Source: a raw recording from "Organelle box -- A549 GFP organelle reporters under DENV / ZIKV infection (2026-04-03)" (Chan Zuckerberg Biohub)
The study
Live A549 human lung adenocarcinoma cells, each well carrying one GFP-tagged organelle marker, were imaged in 3D on a spinning-disk confocal in two uninfected replicate wells, one Dengue-virus well and one Zika-virus well per marker. No dose is given.

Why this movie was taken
It is one field of an uninfected control well (A5), one of 14 control fields for this marker, for comparison with the infected wells. Left panel: GFP-tagged GOLGA2, a Golgi apparatus marker, as the archive's maximum projection (it may not span the cells' whole depth), reduced in size, gamma 0.7, fixed contrast; the brightest parts can saturate. Right panel: label-free phase of the same field, one plane, reconstructed from brightfield. Both are grey. Scale 0.352 µm per pixel. There are only 4 frames, at 0, 6, 12 and 18 h after the first; cells can move, divide or detach unseen between them. In infected wells, filming began a few hours after virus was added. No correction for bleaching, drift or focus was added. Predicted nucleus and membrane channels are not shown. Fields of one well may overlap and are not independent replicates. The recording was not selected for any event.

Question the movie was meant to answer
Without virus, what do the GOLGA2 signal and the cells look like over 18 h, as a baseline for the infected wells?

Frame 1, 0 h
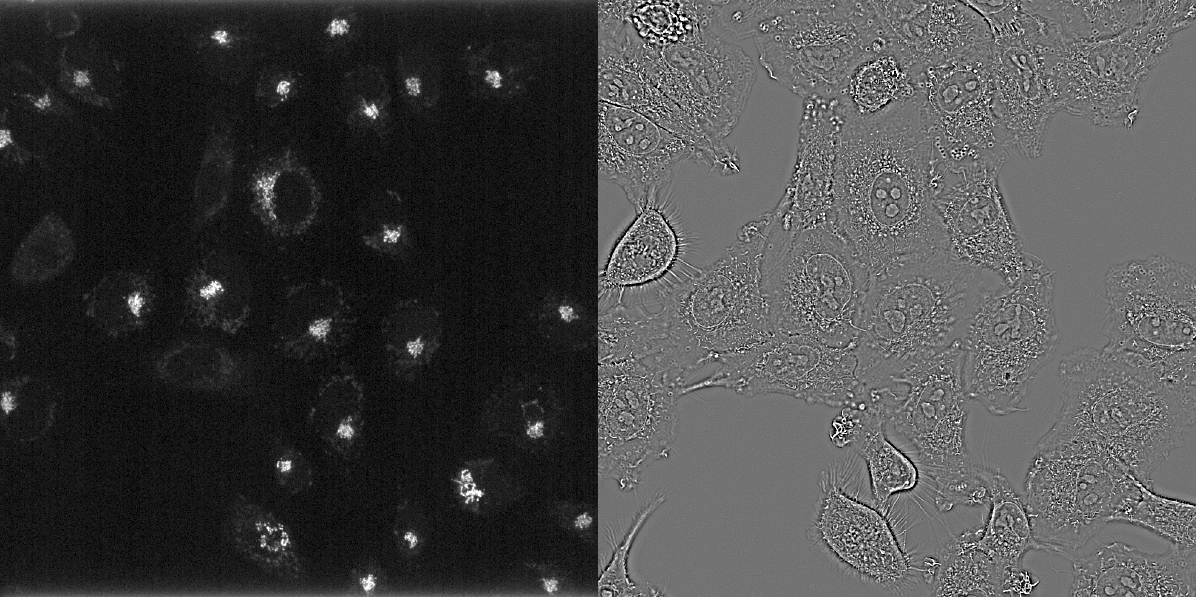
GOLGA2 (GM130) is a matrix protein on the cis face of the Golgi, where it helps tether vesicles arriving from the ER and link stacks into a ribbon. Dynein normally carries Golgi membranes along microtubules toward the centrosome (PMC4620150), so a compact juxtanuclear cluster indicates a centralised secretory pathway. Dengue and Zika viruses assemble at the ER and mature through the Golgi (PMC7902656). These uninfected cells therefore provide the range of Golgi shapes against which any viral rearrangement must be judged.

At this first time point, most A549 cells hold one compact GOLGA2 cluster beside the nucleus, about 26 clusters in the field, with faint puncta around it that may be peripheral Golgi elements or ER-to-Golgi intermediates. The population already varies. A large, well-spread cell with prominent nucleoli carries its Golgi as a broad crescent, about 16 µm long, against the nucleus. A flat, nucleolated cell shows only weak, diffuse signal, probably from low tag expression or Golgi loss, which one frame cannot separate.

The cells form flat islands with about a quarter of the field free to move into. Three contracted cells at island margins bear fine spikes, probably retraction fibres left as their edges withdrew, and their Golgi states differ: one has broken its GOLGA2 into separate bright pieces, one shows only weak diffuse signal and one keeps a compact cluster. Cells entering mitosis round up and break their Golgi apart, which could explain the fragmented one. Interphase cells losing adhesion also leave such fibres (PMC10165398), so shape alone does not decide. Dispersed or missing Golgi signal is not by itself a sign of infection.

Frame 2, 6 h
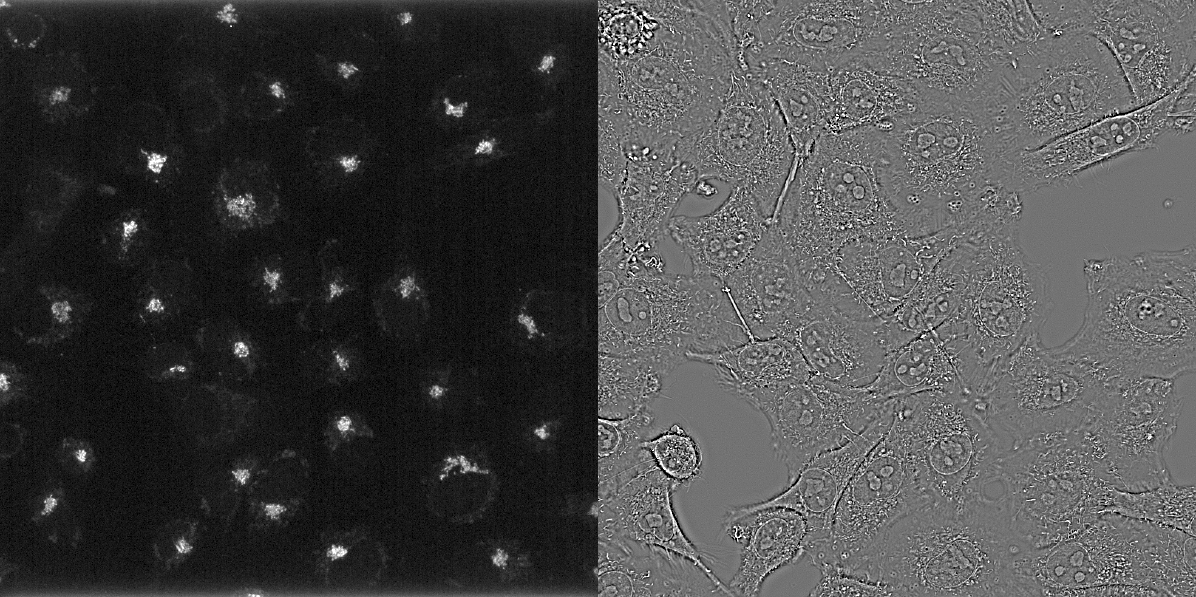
The uninfected A549 cells have spread and moved into much of the open space, while most keep a centralised Golgi. Cell-free area has fallen from about 23% to 8% of the field; the two largest gaps have shrunk to about a half and a third of their earlier area, and compact GOLGA2 clusters have risen from about 26 to 35. Migration into view and division could both contribute, but six-hour sampling cannot apportion them. The three contracted, spiky cells are no longer recognisable; they may have respread, moved, divided or detached. A flat, GOLGA2-faint cell now lies where the contracted cell with diffuse signal stood, and may be that cell after respreading.

A different cell, rounded and finely fringed, sits beside a remaining gap and keeps a compact cluster, so rounding need not bring Golgi dispersal.

The large cell with prominent nucleoli, probably the same one as before, now holds its Golgi as a rounder, granular mass at one side of the nucleus, about 10 µm long instead of 16 µm. Dynein-driven gathering around a repositioned centrosome could do this, as could cell rotation. Another cell carries an elongated, ribbon-like array along its nucleus, and the earlier fragmented Golgi is not identifiable.

Some flat, interphase-looking cells with visible nucleoli still show only faint GOLGA2, which favours low tag expression over mitotic Golgi dispersal.

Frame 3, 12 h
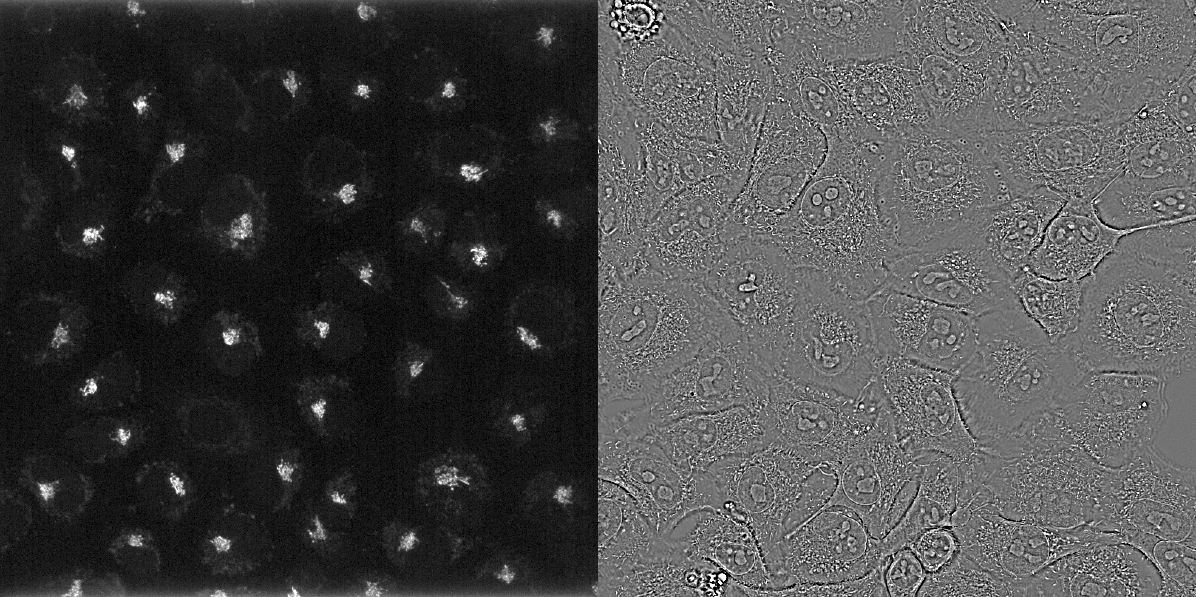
The uninfected A549 cells have closed nearly all the remaining gaps, leaving about 1% of the field free, and now form a nearly continuous layer, each with less free edge. Migration, spreading and division could all contribute. Two small, rounded neighbouring cells near the lower edge, each with a nucleus and nucleoli, may be recent daughters, but no division was captured.

Crowding has not dispersed the Golgi: nearly every labelled cell keeps one juxtanuclear GOLGA2 cluster, and the clusters point in varied directions. The broad, multinucleolated cell at the right margin still holds its Golgi on the same side of the nucleus. In the large cell with prominent nucleoli, probably the same one, the granular mass has moved roughly a sixth of a turn around the nucleus, so the Golgi, or the nucleus beneath it, can turn while staying clustered. Probably the same cell that had a ribbon-like array now has a shorter, denser mass surrounded by puncta, so Golgi shape remodels without virus.

Two flat, nucleolated cells, probably the same two as 6 h earlier, are again GOLGA2-faint in nearly the same places. This further favours low tag expression, since mitosis averaged about 45 minutes in seven human and mouse cell lines (PMC5077699) and these cells show interphase nuclei.

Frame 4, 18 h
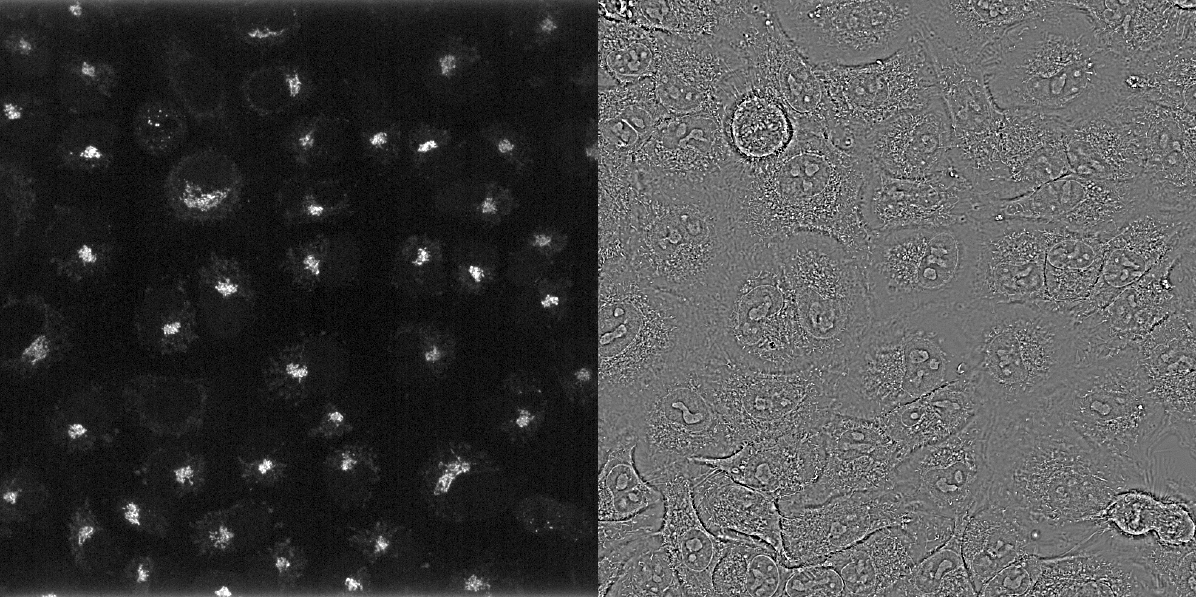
Two A549 sites now look mitotic, with the Golgi cluster lost. One rounded, sharply outlined cell has no visible nucleus and holds scattered GOLGA2 puncta and haze instead of a cluster. At the field edge, two joined, rounded lobes also show only diffuse signal and a few puncta, probably a dividing pair whose Golgi has not yet gathered again. In other mammalian cells, CDK1 phosphorylates GM130, which favours importin-α binding and blocks p115, so vesicles stop fusing and the ribbon breaks up before its partition between daughters (PMC6754406). Death could also round a cell, but the smooth outline and scattered puncta favour mitosis in the first; the pair is less certain because its signal is weak and one lobe is cut off. Six-hour sampling misses entry and reassembly.

The flat layer remains almost continuous, and most interphase cells keep compact juxtanuclear clusters, about 45 in the field. Probably the same large, nucleolated cell that held a granular mass at 12 h now carries a broad crescent, about 16 µm long, along its nucleus, through remodelling or reorientation. The cell whose ribbon had shortened has lengthened it again, from about 12 to 15 µm, so such changes can reverse.

Two GOLGA2-faint, flat, nucleolated cells persist, again favouring low tag expression. The control baseline therefore includes Golgi dispersal by division, so infected wells need cell shape alongside GOLGA2.

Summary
In these uninfected A549 cells, GOLGA2 marks the cis-Golgi. Microtubule motors normally gather it beside the nucleus, and mitosis normally takes it apart. At 0 h the cells formed islands with about 23% of the field free, and most held one compact juxtanuclear cluster. Free area fell to about 8% by 6 h and 1% or less by 12 h, and the nearly continuous layer persisted at 18 h. Compact GOLGA2 clusters in the field rose from about 26 to about 45. Division, migration and spreading could all contribute. Crowding did not disperse the Golgi: the typical cluster stayed a single piece throughout.

Individual Golgi still changed shape: a large, nucleolated cell, probably the same one throughout, had a crescent about 16 µm long at 0 h, granular masses of 10 to 11 µm at 6 and 12 h, and a 16 µm crescent again at 18 h. At 18 h one rounded cell and one two-lobed pair had lost their clusters and looked mitotic; a contracted cell with fragmented Golgi at 0 h may have been entering mitosis. Some flat cells stayed GOLGA2-faint, probably from low tag expression.

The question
Partly answered. All four frames show the baseline: mostly one compact cluster per labelled cell, some crescents or ribbons, peripheral puncta and a few faint cells, within a layer that fills in. The 18 h frame adds probable mitotic dispersal. One other field of this well and one field of the second control well also show mostly compact clusters, with fragmented Golgi in rounded or paired cells that look mitotic.

Rounding alone is not a reliable guide, because the rounded, fringed cell at 6 h keeps a compact cluster. Infected wells should therefore be compared by the fraction of flat, interphase cells with dispersed Golgi, at matched density and time.

One field at six-hour intervals cannot give division or death rates, or the spread between fields and wells. Fixed contrast and saturation limit intensity comparisons.

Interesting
1. Three contracted, spiky cells at 0 h differ in Golgi state: fragmented, diffuse and compact. The fragmented one resembles mitotic-looking cells in other control fields. The diffuse one is as dim as the faint flat cells, and a faint flat cell lies in its place at 6 h, so it may be a low expresser that contracted and respread. Confidence is moderate in the match, low in the cause. Imaging every 5 minutes with DNA and caspase reporters would separate these.

2. The large cell's Golgi shifts by about a third of a turn around its nucleus between 0 and 12 h, then partly back by 18 h. The centrosome may be repositioning, or the nucleus or cell rotating. Confidence is moderate, since the cell also moved and its identity is inferred from its nucleoli. Centrosome and DNA labels, with dynein inhibition, would test this.

3. Two GOLGA2-faint, flat, nucleolated cells are each seen near the same place at 6, 12 and 18 h, one of them probably at 0 h too. Low tag expression is likelier than Golgi loss, with moderate confidence. Staining for endogenous GM130 and a second Golgi protein would decide.

